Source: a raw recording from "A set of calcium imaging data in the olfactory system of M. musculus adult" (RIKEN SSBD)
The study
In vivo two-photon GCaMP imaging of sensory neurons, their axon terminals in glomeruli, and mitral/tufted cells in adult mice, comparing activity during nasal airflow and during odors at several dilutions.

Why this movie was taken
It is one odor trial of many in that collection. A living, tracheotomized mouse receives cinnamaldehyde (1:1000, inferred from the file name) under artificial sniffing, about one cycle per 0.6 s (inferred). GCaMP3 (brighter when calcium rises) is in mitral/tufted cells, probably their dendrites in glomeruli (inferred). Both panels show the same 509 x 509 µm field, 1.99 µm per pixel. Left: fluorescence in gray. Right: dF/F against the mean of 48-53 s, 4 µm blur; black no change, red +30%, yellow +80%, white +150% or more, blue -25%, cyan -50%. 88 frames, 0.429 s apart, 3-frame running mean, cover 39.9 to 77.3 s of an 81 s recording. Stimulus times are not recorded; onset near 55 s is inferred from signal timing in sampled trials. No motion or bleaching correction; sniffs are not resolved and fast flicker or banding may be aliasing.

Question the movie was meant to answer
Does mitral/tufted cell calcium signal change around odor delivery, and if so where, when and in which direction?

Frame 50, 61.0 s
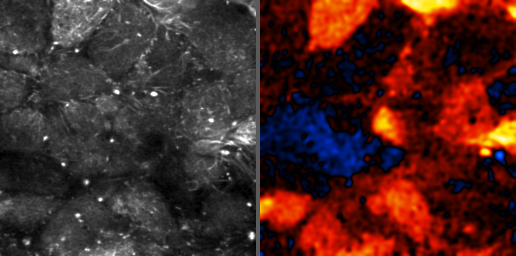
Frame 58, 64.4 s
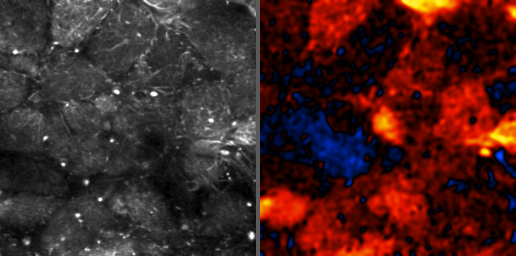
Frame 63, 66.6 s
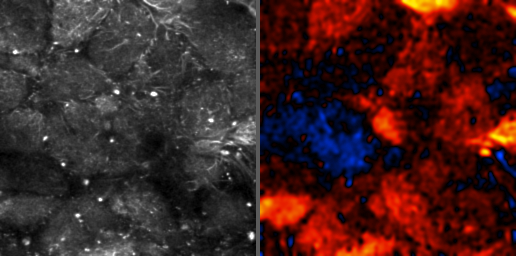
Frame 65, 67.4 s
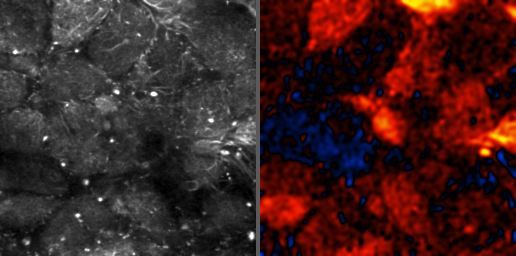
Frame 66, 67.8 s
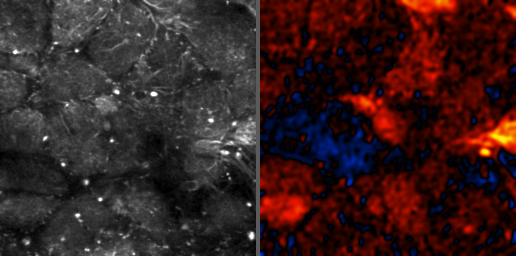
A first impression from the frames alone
A small glomerulus keeps recruiting while its strongly driven neighbour adapts. Seen: its tufts climb from about +10% to +18% by 64.4 s and to about +24–26% by 67.4–67.8 s, and the small domain visibly brightens in raw fluorescence. The adjacent compact glomerulus falls over the same time from about +47% to +20%. It still holds when the compact one collapses at 67.8–68.3 s, then fades by about 70.4 s. Scattered light from the neighbour would fall with it. Inference: slow build-up of receptor input over many sniffs, or disinhibition as the neighbour stops driving shared interneurons. The opposite slopes over about 7 s fit either.

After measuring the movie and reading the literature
A weak glomerulus ramps up as neighbours adapt
During about 12 seconds of cinnamon odor, one small olfactory-bulb glomerulus responds weakly at first and then grows brighter while strongly activated ones around it fade; this happened in three of three trials, and slowly building responses of this kind are already known.

What cannot be tested comes first: receptor-axon signals, other dilutions and no-odor trials of this field were not offered. The cause of the ramp, and its odor specificity, therefore remain open.

The observation is real, for one glomerulus in three of three trials. It is small, bounded and visible at rest at the upper left of the compact central glomerulus. It responds weakly at odor onset, then climbs. In the main movie its grey signal goes from +0.13 at 59-63 s to +0.33 at 66.5-67.8 s, against a pre-odor SD of 0.025, while the compact neighbour falls from +1.66 to +0.89. After ring subtraction the slope is about 0.032 per second in every trial, and it survives other reference sectors, ROI shifts and the use of non-overlapping frames. Pre-odor windows of 20 frames never exceed 0.009 per second. An adjacent inactive glomerulus is flat in all three trials. Running average, display scaling, scatter or drift are thus unlikely to have made it. Aliasing of unrecorded sniffs is unlikely to give a nine-second ramp three times, but slower ripples may be aliased.

The first description needs narrowing. The opposite slopes are clear in two of three trials; in Cinnamaldehyde_1 the neighbour's slope interval reaches zero and the surrounding field also climbs, less steeply. An early dip appears in two of three. Further recruitment of tufts is not resolved.

On mechanism the pixels do not decide. Against release by the compact neighbour: in Cinnamaldehyde_1 it is level while the small one climbs, and late in Cinnamaldehyde_2 both rise; fluctuations correlate positively in two trials and near zero in the third. For it: the ramp follows the neighbour's fall by 2-4 s in all three. Pooled driven glomeruli fall in all three, as pooled disinhibition requires, yet their fluctuations correlate positively with the small one. Three slow traces make all these tests weak.

Slowly growing excitation is favoured at about 55%, mostly by precedent. Glutamate imaging on mitral/tufted tufts has shown facilitating rises over successive sniffs, including in weaker glomeruli beside an adapting strong one, with calcium following glutamate (PMC8059884). Blocking glutamate receptors generally increased such facilitation (PMC8578712). Here the small glomerulus also decays 1.3-2.2 s after its neighbour in three of three, which fits slow kinetics but also a circuit cause.

The record contains no paper text, and the source was not found. The class of response is in print; what remains is one more repeatable example and a weak negative for pairwise disinhibition.

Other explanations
1. Disinhibition by the fading compact neighbour, about 15%. For: opposite slopes in 2 of 3 trials; the ramp follows the neighbour's half-fall in 3 of 3, by 4.3, 2.1 and 2.2 s. Against: in Cinnamaldehyde_1 the neighbour is level (+0.012/s, 60.5-67.2 s) while the small one climbs; from 62.5 s in Cinnamaldehyde_2 both rise (+0.033 and +0.058/s); detrended fluctuations are positive in 2 of 3 (0.76, 0.64) and -0.12 in 1, where inhibition predicts negative. Shift-null SD is 0.25-0.34, and n = 3, so not excluded.
2. Release from pooled inhibition by all driven glomeruli, or from early inhibition, about 22%. For: the pool (glomeruli above +50%, neighbour left out) falls in 3 of 3 (-0.047, -0.040, -0.047/s), and a dip precedes the ramp in 2 of 3. Against: detrended correlation with the pool is positive in 3 of 3 (0.28, 0.44, 0.56). Shared brightness changes could also give that sign, so this is weak evidence.
3. Scatter or neuropil, about 2% as the main cause: ramp survives four reference choices. It may explain part of the early bump and part of the raw climb in Cinnamaldehyde_1.
4. Focus drift, motion, bleaching or slow sniff-frame aliasing, about 5%: inactive neighbour flat in 3 of 3, return to baseline, repeats; a 0.6 s sniff at 0.429 s sampling would beat at about 1.5 s, not 9 s (arithmetic from inferred sniff time). Residuals around the trend peak at about 5 s, so slow waves are aliased or biological, unresolved.
5. Spontaneous fluctuation, about 1%: pre-odor slopes below 0.009/s.

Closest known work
PMC8059884 (opened by passages), the nearest: glutamate imaging on mitral/tufted tufts; slow facilitating rises over repeated inhalations, and in one awake field stronger adaptation in the most sensitive glomerulus with facilitation in others at high concentration; glutamate and calcium time courses correlate (r 0.87 anesthetized, 0.90 awake). Same: a weak glomerulus ramps while a strong one in the same field adapts. Different: that paired example is glutamate, awake, ethyl tiglate; the anesthetized panel used 2 s odor. Left as new here: only one more glomerulus, in calcium, with cinnamaldehyde over about 12 s. PMC8578712 (opened by passages): blocking ionotropic glutamate receptors generally reduces adaptation or enhances facilitation. PMC6768483 (opened by passages): receptor-input glomeruli with different rise times. PMC4585128 (abstract opening only): habituation of glomerular responses after long odor. PMC3761593 (tried, not in the open collection).

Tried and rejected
Pooled trial-residual correlation (-0.43) dropped: it reflects mean offsets between three trials; within-trial values are +0.11 to +0.30, and unrelated glomeruli give -0.71 to +0.74. Order of ramp times across trials not used: main moves from 64.8 to 66.5 s with the method. Colour decode of the compact glomerulus is approximate and plateaus near 28%, so the grey trace was used. The dark lower-left glomerulus (25,175) climbs on slope maps but is mainly an offset response (+0.41 to +0.61 after 68.6 s), not a parallel case. A check stopped on a print error after useful output. My first draft said a dip precedes the ramp, and called the ring flat, without giving counts; a check and a check narrow these to 2 of 3 trials each.

